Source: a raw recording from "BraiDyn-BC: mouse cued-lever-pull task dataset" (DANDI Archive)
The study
25 water-restricted, head-fixed mice were trained over 15 sessions to pull a lever with the right forelimb within 1 s of a tone and hold it for water, during wide-field cortical calcium imaging and behavioural recording. The collection was made to relate cortex-wide activity to movement and to behavioural change during learning.

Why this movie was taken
One excerpt of many, not chosen for its content. Awake male VGluT1-Cre::Ai162 mouse, 120 days old, training day 11. GCaMP6s in excitatory neurons reports population calcium, through intact skull. Olfactory bulbs at top, visual cortex at bottom, left hemisphere on the left. Left panel: blue-excited fluorescence. Right: blue minus violet dF/F against each pixel's 25th percentile, black -7.5% to white +35.1%; some blood-flow signal remains on vessels. 199 frames, 0-59.4 s, 9 raw frames averaged in each (about 0.3 s); scale not recorded. Tones (0.2 s): missed at 3.9, 8.6, 13.3, 57.6 s; followed by successful pulls at 21.8, 50.1 s. Water: 22.1, 50.3 s. Main pulls: 22.0-24.7, 50.8-53.6 s; shorter pulls between 18.0 and 46.3 s. Main licking: 22.1-23.9, 50.5-52.7 s.

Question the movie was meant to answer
Does activity across the dorsal cortex change around tones, pulls, licking, water or other movement, and if so where and when?

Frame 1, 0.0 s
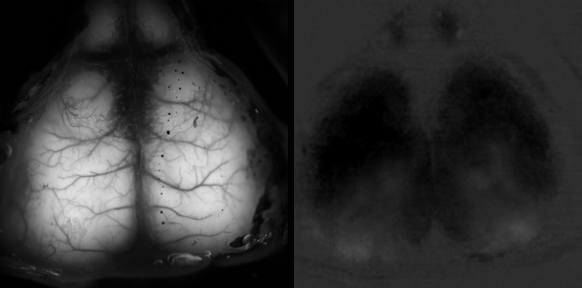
The dorsal cortex of both hemispheres lies under intact skull, from frontal motor areas behind the olfactory bulbs, through somatosensory cortex, to visual cortex at the back, with retrosplenial cortex along the posterior midline. Excitatory neurons carry GCaMP6s; when they fire, calcium enters and fluorescence rises, decaying over roughly a second, so each region reports summed spiking and synaptic input, weighted toward superficial layers and neuropil. Surface vessels absorb light, and blood-volume changes can mimic or mask activity, which the violet subtraction only partly removes. The task links a tone, through auditory and motor circuits, to a right forelimb pull, normally driven mainly by left motor cortex, and then to licking for water. The test is whether these events recruit particular areas or much of the cortex at once.

Before the first tone, frontal motor and anterolateral somatosensory cortex are in a low-activity state: both sides sit below their own 25th-percentile level, more deeply and extensively on the left. Posterior cortex is nearer baseline, with faint patches slightly above it at the back of both hemispheres. This pattern probably reflects a quiet animal with little motor drive, though a decline after earlier activity or residual blood signal could contribute; one frame cannot separate them.

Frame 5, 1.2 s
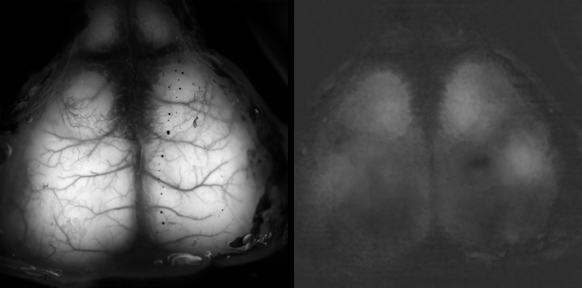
Frontal motor cortex switches on in both hemispheres with no tone or logged pull, so this is activity the mouse generates itself. The low state first extends backward toward the midline and parietal cortex at 0.3 s, while the faint posterior visual patches persist; these fade by 0.6 s as the frontal areas recover. By 0.9 s both frontal areas rise above baseline. Lateral somatosensory cortex follows at 1.2 s, strongly on the right in what is probably the whisker area and more weakly on the left, while a small, more medial right somatosensory patch stays low.

This front-to-lateral order would fit an unlogged movement such as whisking or a postural shift, with motor drive followed by sensory feedback, but a spontaneous arousal-linked wave could look similar. A rise within about 0.3 s favours calcium over slower blood-volume change. The earlier low state now looks like a brief trough in fluctuating activity rather than steady quiet.

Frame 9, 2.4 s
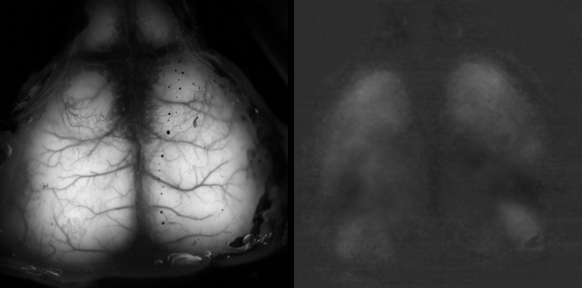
The spontaneous activity spreads from frontal and lateral areas into most of the dorsal cortex, then collapses in the middle, leaving frontal and visual remnants. By 1.5 s somatosensory activity reaches toward the midline on both sides, and the low right patch is filling in. At 1.8 s the signal is broad, strongest in left medial somatosensory to parietal cortex, possibly trunk or limb territory, and visual cortex is already raised with it by about 6%. It fades through 2.1 s. By 2.4 s somatosensory and parietal cortex are near or slightly below baseline, frontal cortex stays moderately raised, and posterolateral visual patches stand out, more sharply on the right, because they fade more slowly than their surroundings.

Visual cortex joins the broad rise and outlasts it, so a wave passing backward is not needed to explain it. With no tone or logged pull yet, body-movement feedback following the whisker-area response is plausible: the body-load sensor averages 0.7 of its session mean over the first 2 s and only 0.2 over the next two. Arousal or eye movement could also contribute. The quick somatosensory fall suggests spiking there has dropped, but delayed blood-volume increase may deepen it.

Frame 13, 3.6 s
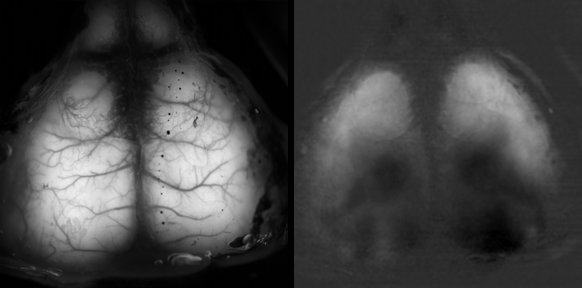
Cortical activity now splits front from back: frontal motor and anterolateral somatosensory cortex are strongly active in both hemispheres, while posterior cortex falls below baseline. The second frontal rise begins anterolaterally at 2.7 s, as the visual patches fade. It extends along the lateral somatosensory margin by 3.0 s, dips slightly at 3.3 s, then fills the medial and posterior frontal areas by 3.6 s. This territory probably includes forelimb and orofacial areas, but the body-load sensor averages only a fifth of its session mean from 2 to 4 s, so a gross limb or trunk movement is unlikely. A small mouth or whisker movement, or preparation without movement, remains plausible; the tone has not yet sounded and no pull is logged.

Paired lows sharpen in medial somatosensory cortex, probably limb and trunk territory, by 3.6 s, which fits a still body. Right visual cortex briefly recovers laterally at 3.3 s, then falls deeply more medially. The fast drops suggest reduced excitatory drive or local inhibition, though delayed blood-volume increase after the earlier broad activity could deepen them. Renewed frontal activity makes a single backward-moving wave an incomplete explanation.

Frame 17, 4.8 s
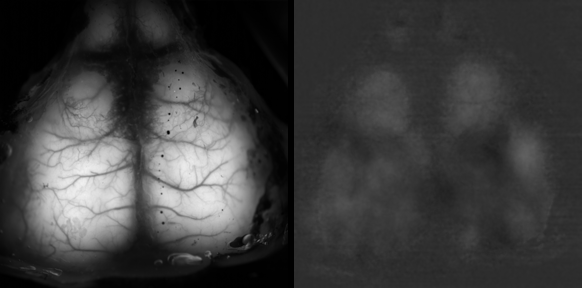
Frontal–lateral activity that began on its own peaks around the missed tone and then shuts down, with no pull. Frontal motor cortex was already strongly active before the tone at 3.9 s. Both lateral somatosensory areas, probably whisker or face cortex, had begun to rise at 3.6 s and roughly double at 3.9 s, reaching about 20% at 4.2 s. The tone could have added to this, but a rise that starts before it mainly continues the earlier frontal-to-lateral sequence.

By 4.2 s the low medial somatosensory areas are filling in, the left ahead of the right. By 4.5 s weak activity covers left parietal and posterior cortex while frontal cortex fades. By 4.8 s most regions are near baseline, with right lateral somatosensory cortex outlasting the left and right medial somatosensory and midline retrosplenial cortex slightly low.

Frontal activity thus falls within the 1 s response window, so no sustained pull-related drive appears. The body-load sensor stays at a fifth of its session mean from 2 to 6 s, so competing limb or trunk movement is an unlikely reason for the miss; whisker movement or inattention remains possible. The fast fall suggests firing has dropped, though delayed blood-volume increase could exaggerate it.

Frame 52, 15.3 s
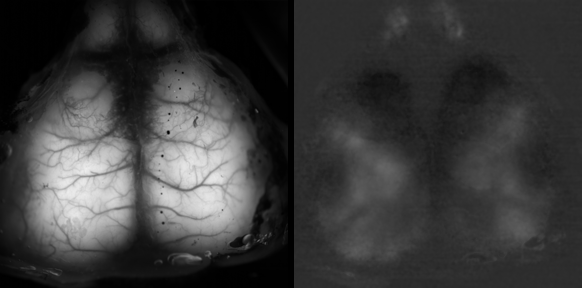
The mouse's cortex runs two larger, slower frontal-to-somatosensory cycles, the first while its body is almost still. Frontal motor cortex climbs from 5.1 s to about 24% near 7.5 s, lateral cortex, probably whisker, reaches about 25% at 8.4 s, and by then nearly the whole dorsal cortex is raised, right visual cortex joining last. Frontal cortex is already fading at the missed tone at 8.6 s, and the other areas fall after it. Body load stays at 0.2–0.4 of its session mean from 2 to 12 s, so this sustained firing probably reflects readiness, arousal or a face or whisker movement rather than limb or trunk movement.

Medial somatosensory cortex, probably limb and trunk, is deeply low at 10.5 s. Frontal and anterolateral cortex are strongly active again from 11.1 to 12.9 s. Around the missed tone at 13.3 s the balance reverses: frontal cortex fades while limb-trunk cortex, rising since 11.4 s, climbs to about 22% by 14.1 s with visual cortex. Body load rises to 1.4–1.5 and licks occur at 13.5–13.8 s, so body feedback fits better than sound alone. By 15.3 s frontal cortex is below baseline and posterior activity is waning. The olfactory bulbs brighten at 14.1 s, just after the licks, possibly with sniffing or blood-flow change.

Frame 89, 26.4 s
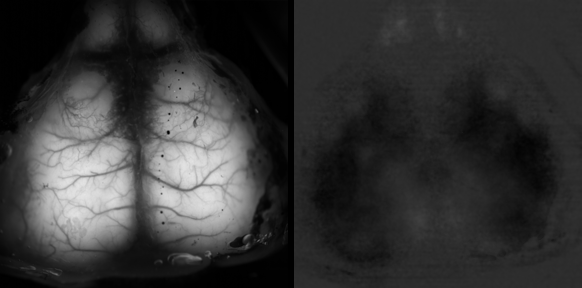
The strongest cortical response so far accompanies vigorous body movement and an uncued pull, before the first rewarded one. Retrosplenial cortex jumps from about 5 to 15% at 16.5 s with visual cortex, while body load averages 2.5 times its session mean over 16–18 s. Limb-trunk somatosensory cortex climbs before the licks at 17.7–18.0 s and the pull at 18.0–18.5 s, reaching about 33% at 18.6 s, while probable whisker cortex stays a dimmer island. The olfactory bulbs brighten at 18.6–19.2 s, and right visual cortex stays high until about 20.4 s.

The body then goes still (load 0.1), and frontal motor cortex rises from 20.7 s, about a second before the tone at 21.8 s, so this drive is not a response to it. By 22.2 s, with pull, water and licking all begun, both hemispheres are broadly active; these overlapping events cannot be assigned separate causes. Frontal activity nears baseline by 24.0 s although the lever is still held. Paired limb-trunk areas stay near 16% past the last lick at 23.9 s, so posture or limb feedback explains them better than licking alone; their symmetry suggests whole-body engagement beyond right-forelimb control. Anterolateral cortex joins from 24.6 s, around release and a brief pull at 25.2 s, before a frontal and lateral low by 26.4 s, probably reduced firing with some blood inflow.

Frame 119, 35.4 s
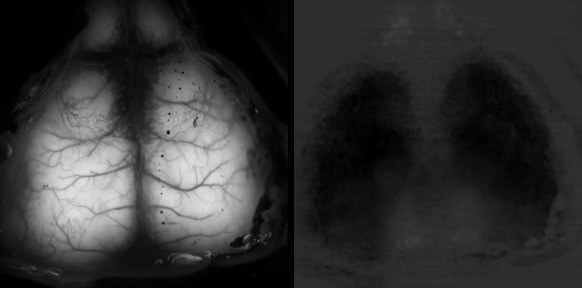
The cortex activates broadly twice, each time with an uncued, unrewarded pull, and sinks into a deep low after each. Small lateral patches, probably whisker cortex, appear by 27.6–27.9 s. Retrosplenial and posterior midline cortex jump to 12% at 28.2 s, just as the mouse pulls (28.3–29.3 s) and licks. Activity is broad by 28.8 s, concentrates in a bilateral somatosensory band, then in visual cortex at 29.7–30.0 s, and falls to a low at 31.2–31.8 s.

Medial frontal cortex and the midline recover from 32.1 s, about half a second before the next pull at 32.7–34.2 s, and almost the whole dorsal cortex is raised by 33.0 s, as licking starts. By 33.6 s activity concentrates in the same band, running from anterolateral to medial cortex. It outlasts the frontal signal, shrinks to paired medial patches, probably limb or trunk, at 34.8 s, and is gone by 35.4 s.

This resembles the rewarded-pull sequence, so the pattern requires neither tone nor water. Pulling, licking and body movement (load 0.9–1.1 in both pull periods, 0.2 between) still occur together and cannot be separated. The swing from low to high within about 1.2 s favours renewed firing over blood flow alone. The olfactory bulbs brighten at 29.4 and 34.2 s, after each lick bout.

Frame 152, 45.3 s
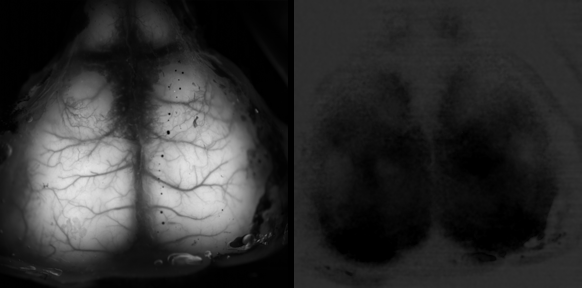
The cortex repeats the uncued-pull sequence twice more, frontal cortex leading the first pull and starting nearly together with the second. Medial frontal and lateral somatosensory cortex, probably whisker, become active at 36.3 s, about 0.8 s before the pull at 37.1–37.9 s. Limb-trunk cortex follows and peaks at about 17% at 38.1 s, as the pull and licking end. After a low, frontal cortex jumps at 41.4 s, within one frame of the pull at 41.5–42.2 s, and by 41.7 s almost the whole dorsal cortex is raised. Outlined vessels at 41.7 s show that some blood signal contributes.

Each time activity concentrates in the bilateral somatosensory band while frontal activity fades. The band's right medial patch lasts longer after the first pull (39.0 s), the left one after the second (faint to 44.7 s). The lingering patch therefore changes side and is not a reliable sign of right-limb use. The olfactory bulbs brighten at 38.4 and 42.6–42.9 s, about a second after licks begin (37.3 and 42.1 s), which fits sniffing coupled to licking, or blood flow.

Frontal cortex is deeply low at 43.5 s and partly recovers, but by 45.3 s the deepest low is in right somatosensory and bilateral visual cortex. Reduced excitatory drive is likely, possibly exaggerated by blood inflow.

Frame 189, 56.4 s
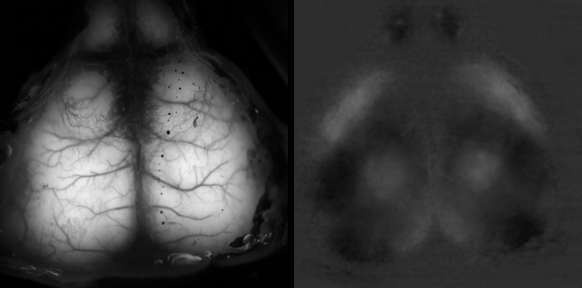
Frontal motor cortex ramps up before the tone while the body is still, and limb and trunk somatosensory cortex takes over once the second rewarded pull begins. A short uncued pull at 45.8–46.3 s first produces the usual band, peaking at 46.5 s, followed by a deep low across the whole dorsal cortex at 48.0 s. Frontal cortex then rises from 48.3 s to about 15% by 50.1 s, with body load at 0.1. The tone sounds at 50.1 s and the pull starts about 0.1 s later, so it was probably already prepared rather than triggered by sound. In self-initiated pulls, motor cortex likewise activates about 2 s before movement (PMC9671502).

Limb-trunk cortex climbs from about 5 to 20% between 50.1 and 51.0 s and holds about 20–26% through holding, past the last lick at 52.7 s and release at 53.6 s, until 54.6 s. Body load stays at 2.3–2.6 from 52 to 56 s, supporting body or limb feedback. The left side is slightly stronger, as in most earlier waves, including ones without a pull.

A low island persists lateral to the band on both sides, probably whisker barrel cortex. Anterolateral frontal cortex joins from 53.1 s without licks, perhaps with a postural adjustment. The band collapses within about 1.2 s of 54.6 s. By 56.4 s anterolateral frontal strips outlast faint medial patches, lateral and visual cortex are low, and the olfactory bulbs have darkened.

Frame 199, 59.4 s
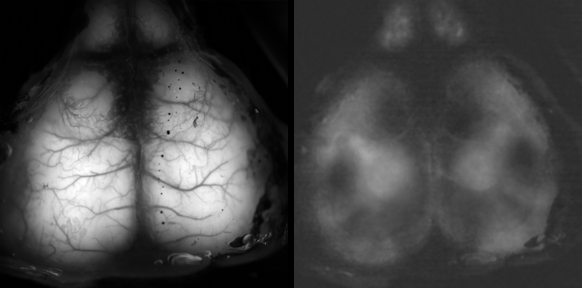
The cortex runs its broad-activation sequence once more around a missed tone, without water or a logged pull but with licking and body movement. At 57.3 s, just before the tone, somatosensory and visual cortex are slightly below baseline and only weak anterolateral frontal activity remains. In the 0.3 s starting at the tone (57.6 s) frontal and midline signals rise, and by 57.9 s almost both hemispheres are raised. Licks follow at 57.8–58.6 s and body load averages 2.0 times its session mean over 58–60 s. This is the tightest match between an unrewarded tone and a rise so far. Tones alone can trigger whisking and a whole-body twitch in mice (PMC13326863), so a sound-evoked movement or arousal response is plausible, though similar uncued events make coincidence possible. Vessels outlined along the midline show some blood signal, but the speed favours renewed firing.

Medial frontal activity then fades while the limb-trunk somatosensory band strengthens to 58.8–59.1 s, larger on the left, and persists at 59.4 s as the probable barrel areas fall low. With the body moving but the lever unpulled, the band fits general body or limb feedback, and its leftward bias is not specific to pulling. The olfactory bulbs brighten from 58.5 s, about a second after licking begins, perhaps with sniffing.

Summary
Excitatory neurons across the dorsal cortex are recruited in repeated, nearly bilateral waves, separated by lows in which GCaMP6s fluorescence drops within about a second. Two patterns alternate. Frontal motor and lateral, probably whisker, cortex can be strongly active for seconds while the body is almost still (2–12 s, frontal peaks of 20–25%). Limb-trunk somatosensory cortex, with visual and retrosplenial cortex, rises when the body moves (13.3–15 s, 16.5–19 s, and every pull). The strongest response, about 33% in limb-trunk cortex at 18.6 s, comes with vigorous body movement that began before the licks and short pull at 18.0 s. Each later uncued pull (28.3, 32.7, 37.1, 41.5, 45.8 s) brings a brief broad wave that narrows to a bilateral somatosensory band. The two rewarded pulls hold that band longer, to about 25 s and 54.6 s, past the end of licking. Frontal drive or readiness followed by body feedback would fit this order, with arousal adding the symmetry; neither is shown directly. Lows probably reflect reduced firing, with residual blood signal contributing to their depth.

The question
Partly answered. Activity clearly changes around pulls and body movement. Limb-trunk cortex reaches half its rise 0.25–0.35 s after the start of each of the five uncued pulls; frontal cortex is earlier, by 0.6–1 s before the first three pulls and close to pull onset for the last two. Across 2 s averages, limb-trunk activity follows the body-load sensor closely (rank correlation 0.82), while medial frontal activity does not (0.09). Water and tone are not needed, since the uncued pulls give the same sequence. Tones have no consistent effect: frontal activity precedes those at 3.9, 21.8 and 50.1 s, is fading at 8.6 and 13.3 s, and rises at 57.6 s, together with licking and movement. Licks accompany nearly every pull, so licking cannot be separated from pulling, although the rewarded plateaus outlasting licking favour limb or postural feedback. Two rewarded trials and no whisker or face record prevent firm assignment of causes.

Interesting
1. The mouse may be timing its pulls rather than reacting. Pulls start almost every 4.4 s from 28.3 to 50.2 s, close to the 4.7 s spacing of the first three missed tones. The last falls about 0.1 s after its tone, following a frontal ramp of about 1.8 s. Mice pulling a lever without cues can learn a 3 s waiting period, and motor cortex activates about 2 s before an unrewarded limb movement (PMC9671502). The spacing is certain; the timing strategy is a guess. Varying the tone interval, and comparing very fast with slower responses, would test it.

2. Frontal cortex and limb-trunk cortex relate differently to body movement. The same mouse showed the split on training day 1 (0.70 limb-trunk, -0.46 frontal), but on day 9 both were positive (0.63, 0.50), as in another mouse (0.83, 0.80), so it depends on session. Probable barrel cortex stays a low island beside active limb-trunk cortex (18.6, 54.0, 59.4 s) yet is among the most active areas at 4.2 and 8.4 s. Whisking, readiness or suppression of touch could explain this. Whisker video and whisker-stimulation mapping would test it.

3. The olfactory bulbs brighten after licking starts, usually by about a second (14.1, 18.9, 23.7, 29.4, 34.2, 38.4, 42.6, 46.8, 52.5, 58.8 s; correlation 0.68 at a 0.9 s lag). One peak, at 54.9 s, has no licks but comes during body movement, and the lick link is weaker on this mouse's other two days. Sniffing coupled to licking or movement is plausible, but blood flow could contribute. Recording respiration, with a calcium-insensitive control fluorophore, would separate them.

